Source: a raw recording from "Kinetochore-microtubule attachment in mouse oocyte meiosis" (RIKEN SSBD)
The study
The authors ask how the stability of attachments between kinetochores and spindle microtubules is regulated over time and space during meiosis I in mouse oocytes, including the role of Aurora B and C kinases.

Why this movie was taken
It is one of a set of oocytes expressing a FRET sensor of Aurora B/C activity fused to histone H2B, which places it on chromosomes. The archive says 500 nM AZD1152, an Aurora kinase inhibitor, was added 1.5 h after nuclear envelope breakdown. The frame of addition is not recorded, and the set may include untreated controls, so this oocyte's treatment is uncertain. Left: confocal fluorescence, maximum projection of 5 planes 5 µm apart; green is the donor (shorter-wavelength) channel, magenta the acceptor (longer-wavelength). They are scaled separately, so hue is not a calibrated FRET ratio. Right: transmitted light, middle plane. 47 frames, about 5.03 min apart, 0 to 231.3 min; field 30 µm, 0.119 µm per pixel. The stage at the first frame is not recorded. Whole-field jumps are probably microscope re-centring. Images are smoothed with fixed contrast; bleaching is uncorrected.

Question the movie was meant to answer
Does Aurora B/C activity reported on the chromosomes change over time during meiosis, and does the inhibitor affect it?

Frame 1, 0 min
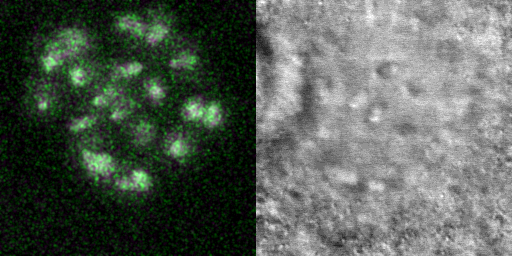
This is a mouse oocyte in meiosis I, whose 20 bivalents (paired homologous chromosomes, each held together by crossovers and cohesin) must be pulled to opposite poles of a spindle built without centrosomes. Microtubules self-organise around the chromosomes, and kinetochores capture them, at first often incorrectly. Aurora B and C, in the chromosomal passenger complex, phosphorylate kinetochore proteins so that wrong attachments let go. In other work, attachments stabilise gradually over hours as this phosphorylation gives way to dephosphorylation. The H2B-linked sensor reports that kinase-phosphatase balance on chromatin; in the commonly used design, phosphorylation lowers FRET, raising donor relative to acceptor. If AZD1152 was given here, it should shift the balance toward dephosphorylation.

The chromosomes are now condensed but not congressed: well over a dozen separate clumps, some probably overlapping bivalents, are scattered through a volume about 20 µm across, with no plate or spindle axis. They lie in a smooth, granule-poor region with no clear nuclear envelope or nucleolus, so the oocyte is probably near or soon after nuclear envelope breakdown, before a bipolar spindle has organised them. Both channels label every clump, so the sensor is on chromatin, but this single frame cannot reveal kinase activity.

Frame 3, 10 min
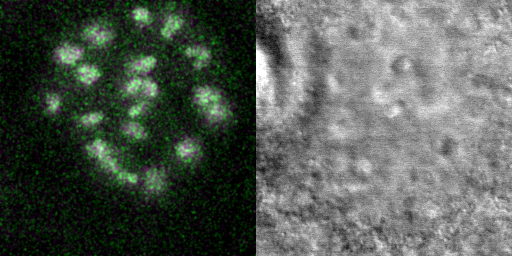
The bivalents are being moved individually, with no common pole-to-pole direction yet, as expected while microtubules are still organising. Relative to its neighbours, one bivalent at the inner edge of the group shifts about 2 µm inward and comes to lie beside the central ones. On one flank a large clump resolves into two. On the opposite flank, chromatin that was compact becomes a strand about 6 µm long, either a bivalent pulled along its length or two lying end to end.

Most chromosomes now form a loose outer ring around a short central row, with a clearer gap between them. This could be an early step toward chromosomes being carried to the surface of a microtubule ball, which happens in mouse oocytes before a plate forms. However, the flattened projection cannot place the central ones in depth, and microtubules are unlabelled.

Donor and acceptor both remain on all chromosomes. The acceptor-to-donor ratio rises by about 7%, mostly in the last 5 min. This is above the frame-to-frame scatter but small, so a fall in Aurora B/C phosphorylation of the sensor is possible and not yet secure.

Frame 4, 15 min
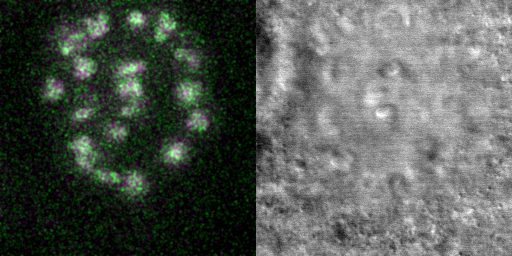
Microtubule forces, and perhaps motors on the chromosome arms, are probably still rearranging the bivalents individually, but the overall ring is retained. On one flank, two touching bivalents separate, their centres moving from about 2 to 3.5 µm apart. In the central row, two that lay side by side now overlap as one compact clump, either brought together or turned so that one lies above the other.

The strand from 10 min thins in the middle and resolves into a thicker clump and a shorter piece, favouring bivalents lying end to end over one being stretched.

Beyond the whole-field shift, the chromosomes turn slightly together, by about 5°, as if held by a shared microtubule mass, although rotation of the oocyte would look similar. The ring persists without widening, supporting a stable arrangement around the central chromosomes, still with no plate or spindle axis.

The sensor is now moving toward the acceptor: the acceptor-to-donor ratio rises by about 13% in 5 min, with the donor dimming while the acceptor holds. In the usual design this means higher FRET and less phosphorylation, so Aurora B/C activity on chromatin may be falling, although donor bleaching alone could give this step.

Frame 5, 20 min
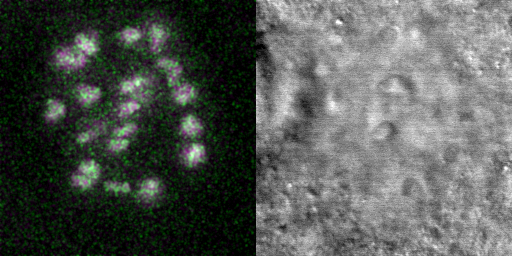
The bivalents in the middle keep being repositioned individually while the outer ring holds. One central bivalent moves away from the upper pair toward its lower neighbour, narrowing the distance between their centres from about 3.3 to 2 µm. The compact clump beside it resolves into a sharp bar and a dimmer patch, probably at another depth, supporting the earlier reading that two bivalents had overlapped.

Several central bivalents now look like short bars tilted the same way. Microtubules may be starting to orient them along a shared direction, but the outer bivalents show no such order and one frame cannot establish a spindle axis.

After allowing for re-centring, the set swings back by roughly 8°, opposite to the slight turn at 15 min, with most outer bivalents keeping their order. Coherent motion fits a shared microtubule mass, but such rocking could equally come from the whole oocyte.

The sensor keeps shifting on essentially every chromosome. The acceptor-to-donor ratio rises by another 15% in 5 min, with the donor falling while the acceptor brightens. Donor bleaching alone would not brighten the acceptor, so rising FRET is likely, meaning less phosphorylation in the usual design and probably falling Aurora B/C activity.

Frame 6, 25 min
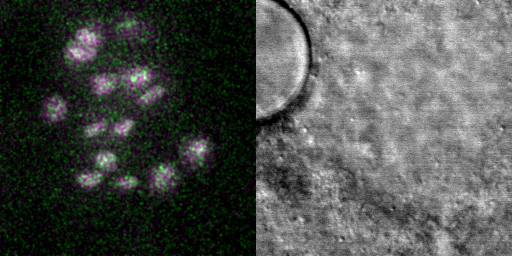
The oocyte has most likely rolled or shifted in depth, so the apparent reorganisation of its chromosomes cannot be credited to the spindle. The cytoplasm in the middle plane is replaced within 5 min, and a smooth, sharply bounded sphere, roughly 15 µm across if complete, now lies beside the chromosome region. It is probably an oil droplet left by injection of the sensor RNA, though a large vacuole is possible.

About 14 clumps remain visible, a few fewer than before. One flank of the ring is largely empty and one upper bivalent is faint. The missing bivalents are probably outside the sampled depth or hidden behind others, so this is not evidence of chromosome loss or congression. This also weakens the idea that a shared microtubule mass rocked the ring, since whole-oocyte motion now looks more likely.

Several inner bivalents are still short bars with similar tilts, but there is no plate. The sensor signal moves a further 18% toward the acceptor on the chromosomes that remain in view. It continues the preceding trend with the donor dimming and the acceptor unchanged, so the new view is unlikely to have created it. In the usual design this means that phosphorylation by Aurora B/C is still giving way to dephosphorylation.

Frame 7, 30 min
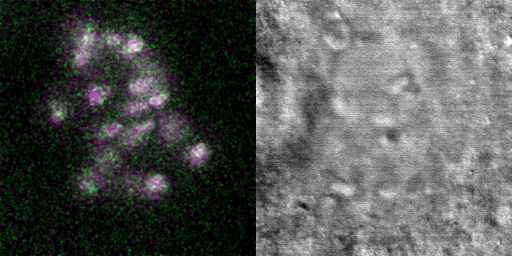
The oocyte or the focus has most likely shifted in depth again, bringing different bivalents into view. The large droplet has left the middle plane, and the smooth, granule-poor region is back around the chromosomes, with small refractile bodies, some of which roughly match the positions of labelled bivalents. About 16 clumps are now distinguishable, including several on the flank that looked empty at 25 min. This supports the earlier view that the missing bivalents had been out of depth or hidden, not lost.

Several outer bivalents keep nearly the same relative positions, so the overall arrangement survives. Inner bivalents now look more crowded, with neighbouring short bars about 2 to 3 µm apart and some still sharing a tilt. Microtubules may be gathering and orienting them, but chromosomes newly projected from other depths could produce the same crowding. No plate or spindle axis is evident.

The acceptor-to-donor ratio barely changes in these 5 min, about 2%, but holds the level reached at 25 min, roughly two thirds above that at 0 min. Bivalents newly brought into view are therefore shifted too, which fits a fall in Aurora B/C phosphorylation across the chromosome set and not just on one side of it.

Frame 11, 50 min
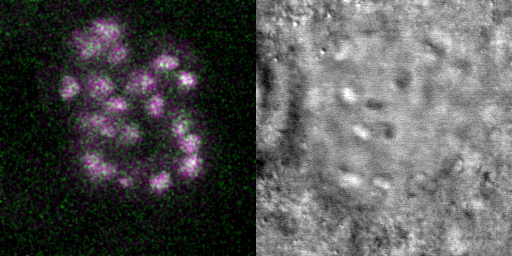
The bivalents are still unaligned, at least 20 min after the view last shifted, so no bipolar spindle has yet gathered them into a plate. The oocyte or focus shifted twice more: the droplet returned to the middle plane and hid part of the chromosome set, then left. About 18 clumps are now distinguishable, again supporting sampling rather than loss. Refractile bodies in the granule-poor region line up well with several clumps, so they are most likely the bivalents themselves.

Over the last 5 min, with the depth similar, one inner bivalent appears to move 1.5 to 2 µm outward and join a chain of two on one flank. This helps open a chromatin-poor space about 6 µm wide. Microtubules may be pushing bivalents toward the surface of their mass, but depth remains unresolved. The bars now point in varied directions, weakening the earlier hint of a shared spindle direction.

The sensor moves about another 22% toward the acceptor, nearly all of it by 40 min, then levels off at about twice its starting ratio. The depth shifts do not interrupt the trend, and since 0 min the donor has fallen by about 30% while the acceptor has risen by over 40%, which donor bleaching cannot explain. Aurora B/C phosphorylation of chromatin has probably dropped strongly, through inhibitor or natural decline, although acceptor maturation could contribute.

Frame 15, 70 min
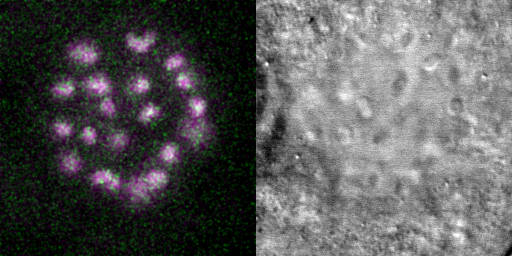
The bivalents are spreading apart into a more even arrangement, most likely because the growing microtubule mass is pushing them toward its surface, with motors on their arms probably helping. The clusters of 50 min loosen gradually, most clearly after 60 min, when the flank chain opens into spaced clumps. By 70 min about 19 clumps are distinguishable, close to the expected 20 bivalents: some 13 form a rounder ring and six lie inside it.

The ring stays about 17 to 19 µm across, so the bivalents are redistributing without the group expanding. The droplet edge stays beside them, making a large roll less likely to explain this. The inner ones may sit on the upper or lower face of a shell, though depth is unresolved. They argue against a finished chromosome belt seen along its axis, and there is still no plate.

One outer clump has become a persistent U, its ends pointing outward, perhaps a bent bivalent with arms pushed away or two touching bivalents.

The sensor's acceptor-to-donor ratio has stopped rising and stays within about 2% of its new level, so the proposed fall in Aurora B/C phosphorylation is complete by now and the bivalents are spreading at a steady, low reading.

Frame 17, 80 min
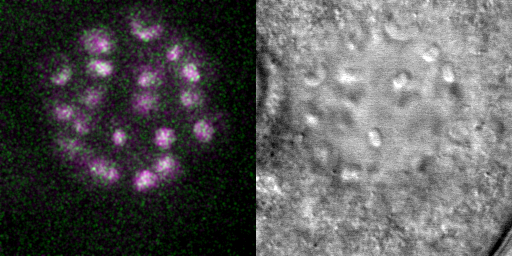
The microtubule mass still holds the bivalents in a shell-like arrangement, moving individual ones without yet aligning them. About 19 clumps remain in a loose ring still about 17 µm across, so the spreading seen up to 70 min has slowed or stopped. Two neighbouring bivalents on one flank close from about 4 to 3 µm by 75 min and stay there. By 80 min, on the opposite flank, one moves about 1 µm outward as its neighbour comes to lie inside the ring. Such opposing moves suggest local pushes and pulls rather than a common poleward force.

Some bivalents sharpen while others blur, so depth shifts or a slight tilt probably contribute. The U persists and matches a continuous crescent in transmitted light, favouring one bent bivalent over two touching ones.

The sensor stays at its plateau, with the same acceptor-to-donor ratio in dim and bright chromatin, so phosphorylation looks uniformly low across the set. If recording began near nuclear envelope breakdown, any inhibitor would be due around now, well after the sensor changed. An inhibitor cause for that change would need recording to have begun later, or the drug to have been added earlier.

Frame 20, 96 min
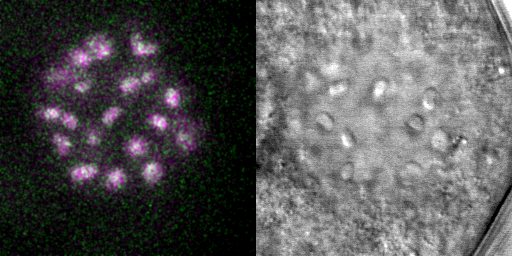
The bivalents are still unaligned, and much of their rearrangement probably comes from the whole microtubule-chromosome ball or the oocyte turning, with individual chromosome movements on top. The set turns by about 7°, spread evenly over the interval, while most outer bivalents keep their order. Three bivalents, two in the ring and one central, shift about 2 µm the same way relative to the group. This fits one face of a shell sliding over the other as it tilts, as do the changes in which bivalents look sharp.

One moves inward until it nearly touches a central bivalent, their centres closing from about 4 to 2.3 µm, while the two central bivalents separate from about 2.8 to 4.2 µm. Microtubules may be drawing chromosomes inward, but tilt could mimic this.

About 19 clumps remain in a ring narrowed from about 17 to 16 µm, so spreading has ended; any tightening is too slight to call congression. The sensor ratio holds its plateau with no step, so if an inhibitor was added near this time it produced no further measurable fall in Aurora B/C activity.

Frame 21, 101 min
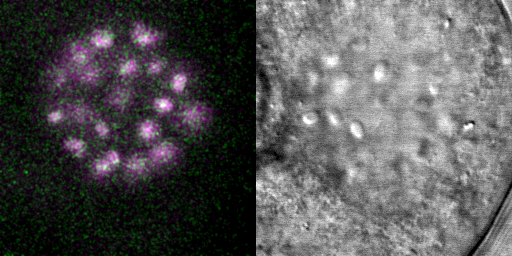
The whole chromosome set swings back by roughly 8° in 5 min, opposite to the slow turn of the previous interval and nearly cancelling it, and the bivalents stay unaligned. About 19 clumps remain in a ring still about 16 µm across, and most keep their order. Several, including a central one, blur while a neighbour sharpens, and different bivalents occupy the middle plane, so a tilt or depth shift accompanies the turn. A refractile body that is probably the same one, outside the ring, moves the same way as the nearest bivalents, and the surrounding cytoplasm also changes. Together with the reversal, this favours the oocyte or its interior rocking over a spindle rotating by itself.

The bivalents that nearly touched at 96 min move apart again, their centres widening from about 2.3 to 3.1 µm, which weakens the suggestion that microtubules were drawing chromosomes inward. On the ring, one elongated clump becomes clearly two-lobed, perhaps a bivalent turned to show its two homologs.

Both sensor channels dim by about a fifth with the blurring, but their ratio does not move, so Aurora B/C activity on chromatin shows no change.

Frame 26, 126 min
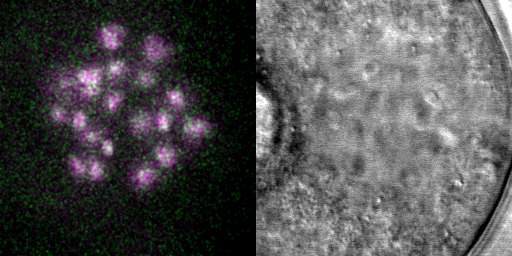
The bivalents are still being repositioned locally, with neighbours drawing together or apart over about 25 min, while the shell-like arrangement keeps its overall size of about 16 µm. The two-lobed clump noted at 101 min keeps resolving, its lobes moving from about 1.8 to 2.9 µm apart with some fluctuation, so it was more likely two overlapping bivalents than one bivalent showing its homologs. As one lobe comes to lie inward, the other ends up about 2 µm from its outer neighbour, and a gap beside them in the ring widens from about 4 to nearly 6 µm. Microtubules and arm motors probably drive this, although depth shifts, clearest at 116 min, could contribute.

The coherent turning of the whole set does not clearly continue. About 20 clumps can now be distinguished, matching the expected bivalents, with no plate or spindle axis. The absence of alignment cannot be credited to an inhibitor, because mouse oocytes normally take hours to form a bipolar spindle. Donor-acceptor balance shows no consistent shift, so no change in Aurora B/C activity can be read.

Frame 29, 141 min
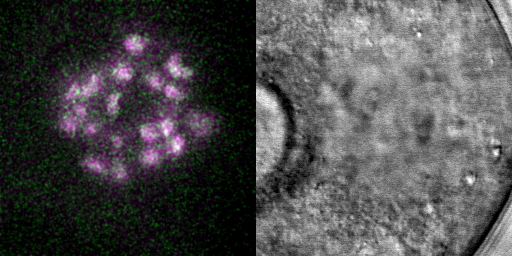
Local forces are drawing bivalents together into clusters while the middle of the group clears, still without a plate. On one flank, two that lay about 6.5 µm apart close progressively to about 3 µm, while two beside them close from about 4 to 2.5 µm, so four now sit in a compact group. Microtubules and arm motors probably drive this, but a shell tilting in projection could bring bivalents on its two faces together in the same way. The droplet changes appearance at 131 min and several bivalents blur then sharpen, so depth did shift.

About 20 clumps remain in a ring of roughly 15 to 16 µm, now surrounding a chromatin-poor space 6 to 7 µm across with one bar at its edge. This is a tentative hint of a chromosome belt forming around a young spindle, seen roughly along its axis, as in other mouse oocytes at this stage, though microtubules are unlabelled.

The donor-acceptor balance shows no consistent shift, so no Aurora B/C change can be read.

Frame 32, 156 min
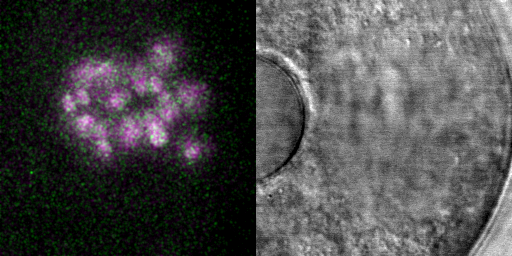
The chromosome set turns as a unit again while its body becomes an oval, as expected if a chromosome belt around a young spindle is tilting toward side view, or if its bivalents are starting to gather toward a plate. Over 15 min three outer bivalents each shift 3 to 4 µm in the same rotational direction, and the whole set turns about 23°, mostly after 146 min and without swinging back. The main group, leaving out these three, narrows to about 11 µm across its short axis, most clearly by 156 min, but stays near 16 µm along its length.

The droplet stays on the same side of the chromosomes, so the set may be turning inside the oocyte. However, its edge changes sharply by 156 min and many bivalents blur, so a depth shift or tilt contributes. Only about 15 clumps separate now, probably through overlap.

The open centre of 141 min shrinks to about 3 µm beside the persistent inner bivalent, so neither belt nor congression is established. The donor-acceptor ratio stays at its plateau despite the blurring, so the turn and flattening happen without a detectable change in Aurora B/C activity.

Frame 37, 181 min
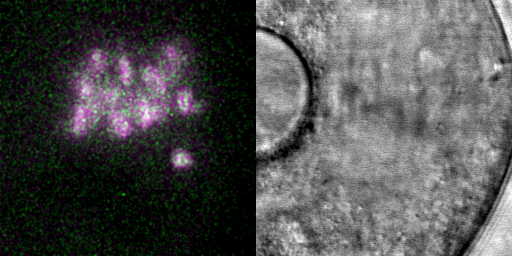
The bivalents are probably being oriented and gathered along an emerging spindle axis, the strongest sign so far of bipolar organisation, though no tight plate has formed. Up to 171 min they still surround an open space. By 181 min that opening has largely filled, and the main group has flattened from about 13 to 10-11 µm across its short axis while staying about 13-14 µm wide. Four or five bivalents are now bars with similar tilts across this flattening group, as expected if microtubules are pulling homologous kinetochores toward opposite poles. This favours the belt-to-plate reading, but a belt tilting toward side view would look similar. The droplet edge changes by 161 min and then varies less, making a large depth jump less likely.

One outlying bivalent stays behind: its distance to the nearest clump widens from about 5 to nearly 7 µm, mostly after 171 min. It may be mono-attached or not yet congressed.

The donor-acceptor balance shows no consistent Aurora B/C change.

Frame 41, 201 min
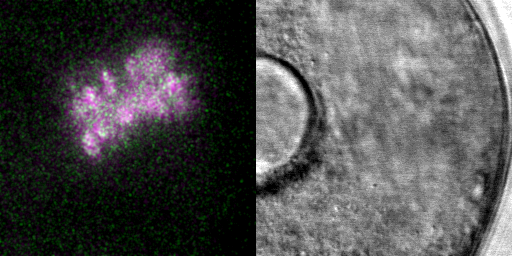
The bivalents are now congressing into a broad, plate-like band, which strengthens the case for a bipolar spindle, although the band is still too thick and uneven for a tight metaphase plate. The bivalent that lagged at 181 min rejoins step by step: its distance to the nearest clump shrinks from about 7 µm to 5.5, 4.5 and just under 4 µm, and by 201 min it has merged with the group. Such steady approach over 20 min fits a late congression, driven probably by kinetochore microtubules and arm motors, and argues against it being permanently misattached.

The group's lower margin becomes nearly straight from 186 min, and its short axis narrows to about 8-9 µm while its length stays near 15 µm. Another protruding bivalent is also drawn closer. The band turns by roughly 20°, perhaps by spindle or oocyte rotation. Blurring and changes at the droplet edge mean depth shifts contribute, and individual bivalents can no longer be counted.

The acceptor-to-donor ratio stays within a few per cent throughout, about twice its value at 0 min, so the bivalents gather into the band without any detectable return of Aurora B/C phosphorylation on chromatin.

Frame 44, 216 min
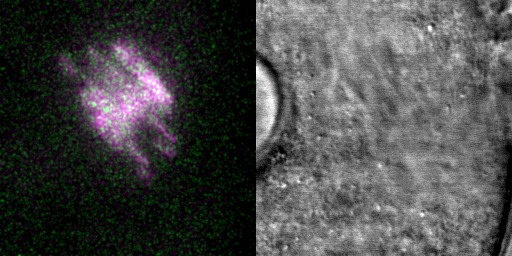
The spindle is now probably pulling homologous kinetochores hard toward opposite poles, stretching the bivalents along its axis. Little changes by 206 min. At 211 min bars line up across the group, and by 216 min they are long and parallel: one side carries a bar about 9 µm long, and two thin strands reach 5-6 µm beyond the main mass. They run roughly across the 201 min band, as bi-oriented bivalents should. The group narrows across this axis from about 15 to 12 to 9 µm and extends to about 18 µm along it, as expected if a bipolar spindle is elongating and slimming. Rather than tightening into a plate, the band has become drawn out; strands at both ends suggest uneven or off-centre pulling.

Homologs have not separated into two sets, so this is not evidence of anaphase. The axis turns about 30° after 211 min as the oocyte shifts, so tilt exaggerates the change. Thin strands look acceptor-weighted, but weak donor signal prevents an Aurora B/C reading.

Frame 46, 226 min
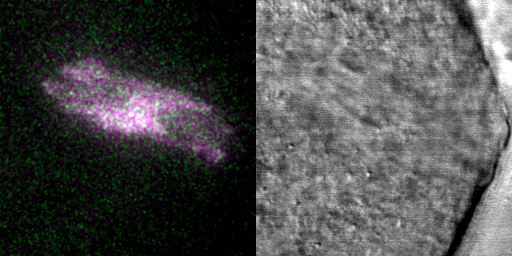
The chromatin is being drawn out along what is probably an elongating spindle, with no metaphase plate. It lengthens from about 18 to 23 µm by 221 min, then only to about 24 µm, while its width falls from about 9 to 7 µm. The bivalents may be strongly stretched between opposing kinetochore pulls, spread along the spindle, or both. The earlier thin strands give way to diffuse chromatin reaching both ends, with the densest mass still between them. Abnormal anaphase with lagging homologs is possible, but no gap divides two sets. The congression inferred at 201 min was therefore at best temporary, or partly a tilted view.

The axis turns about 30°, mostly by 221 min, and one end comes from about 9 to 2-3 µm from the oocyte edge. This could be spindle migration toward the cortex, although the oocyte also shifts.

Aurora B/C inhibition can cause misalignment in other work, and the sensor still sits at the acceptor-weighted level reached by about 50 min. That would fit continued low activity, but treatment is uncertain and the ratio does not change as the chromatin is drawn out.

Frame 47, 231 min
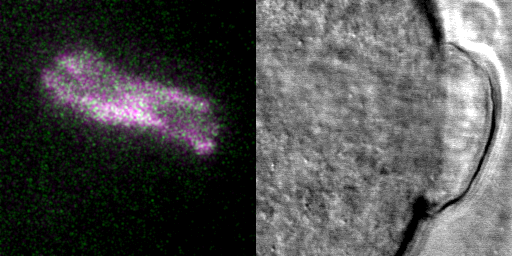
The oocyte is now starting to push out what is most likely its first polar body, so it has probably entered anaphase I without dividing its chromosomes into two sets. The slight bulge in the cortex at 226 min becomes a smooth dome about 20 µm wide and 6-7 µm tall, notched at both edges, with the near end of the chromatin now lying inside it. Chromatin and spindle close to the cortex are known to trigger such outgrowth through actomyosin, although a large bleb remains possible and the base has not pinched.

The chromatin stays about 22 µm long, continuous from end to end. Two tracks flank a dimmer core, as if chromosomes were strung along the spindle surface. The stretching since 211 min was therefore probably the start of abnormal anaphase, rather than only strained bivalents.

This exit is early if filming began near nuclear envelope breakdown, as expected if loss of Aurora B/C activity weakened the spindle checkpoint. The sensor ratio, still about twice its starting value, fits low activity, though treatment is uncertain. In other work, oocytes lacking both kinase activities override the checkpoint and begin extruding polar bodies that they later retract (PMC3937256), so this outgrowth may not complete.

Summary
A mouse oocyte must assemble a spindle around 20 bivalents, orient homologous kinetochores toward opposite poles, then divide asymmetrically. Microtubules were unlabelled, so spindle behaviour is inferred from chromosomes. At 0 min the condensed bivalents were scattered. Between about 10 and 50 min, the Aurora B/C sensor on all of them shifted strongly toward its acceptor, then stayed there. By 70 min about 19 separate clumps formed a loose ring with some inside, probably a shell around a microtubule mass. It persisted to about 126 min while individual bivalents shifted and the set or oocyte sometimes rocked. From 141 to 201 min an open centre appeared, then filled, and bivalents gathered into a broad band, including one outlier that rejoined after 181 min. Tilt may have exaggerated this, and no tight plate was seen. From 211 min the chromatin was drawn out along one axis to over 20 µm. By 231 min a cortical dome, probably the first polar body, had grown over one end of still-continuous chromatin, which suggests an abnormal anaphase I.

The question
The reported activity does change. The acceptor-to-donor ratio doubles, from 0.67 at 0 min to 1.12 at 30 min and about 1.37 by 50 min, then stays within about 10% to the end. (Values depend on display scaling; the relative change does not depend on it much.) The donor falls by about 30% while the acceptor rises by over 40%, in bright and dim chromatin alike, so bleaching or depth cannot account for it. In the usual sensor design it means lost phosphorylation. Three other oocytes of the set show no such rise, at most about 10%, which argues against an imaging drift. An inhibitor acting early in the recording is therefore a strong candidate, especially if filming began about 1.5 h after nuclear envelope breakdown. If filming began nearer breakdown, the drug would be due around 90 min, where there is no step, and the fall would be natural. Acceptor maturation is also possible. Addition time and treatment of each oocyte are needed.

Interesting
1. The cortex bulges at 226 to 231 min while chromatin spans the spindle's probable length without two separated sets. Cell-cycle exit may have preceded alignment or complete homolog resolution, perhaps through a weakened checkpoint, as reported when both Aurora B and C activities are lost (PMC3937256). Another oocyte of the set also pushes out a polar body, near 206 min, with unseparated chromatin, although its ratio changed little. I am moderately confident in the outgrowth, less in anaphase. Securin or cyclin B1 reporters, Mad2 imaging and longer filming would test it.

2. At 231 min two chromatin tracks flank a dimmer core and meet at the inner end. Chromosomes may coat the spindle surface, with arms stretched or trailing. The pattern is clear in projection, but its cause is uncertain. Finer optical sections with labelled tubulin and kinetochores would distinguish stretched bivalents from scattered homologs.

3. The chromosome set turned with its order largely kept. It moved about 7° one way from 80 to 96 min and 8° back by 101 min, then about 23° without reversal from 141 to 156 min. The rocking looks like whole-oocyte motion; the later turn, as the group flattened, may belong to the spindle. Tracking cytoplasmic landmarks in 3D, with and without actin or microtubule inhibitors, would separate these.

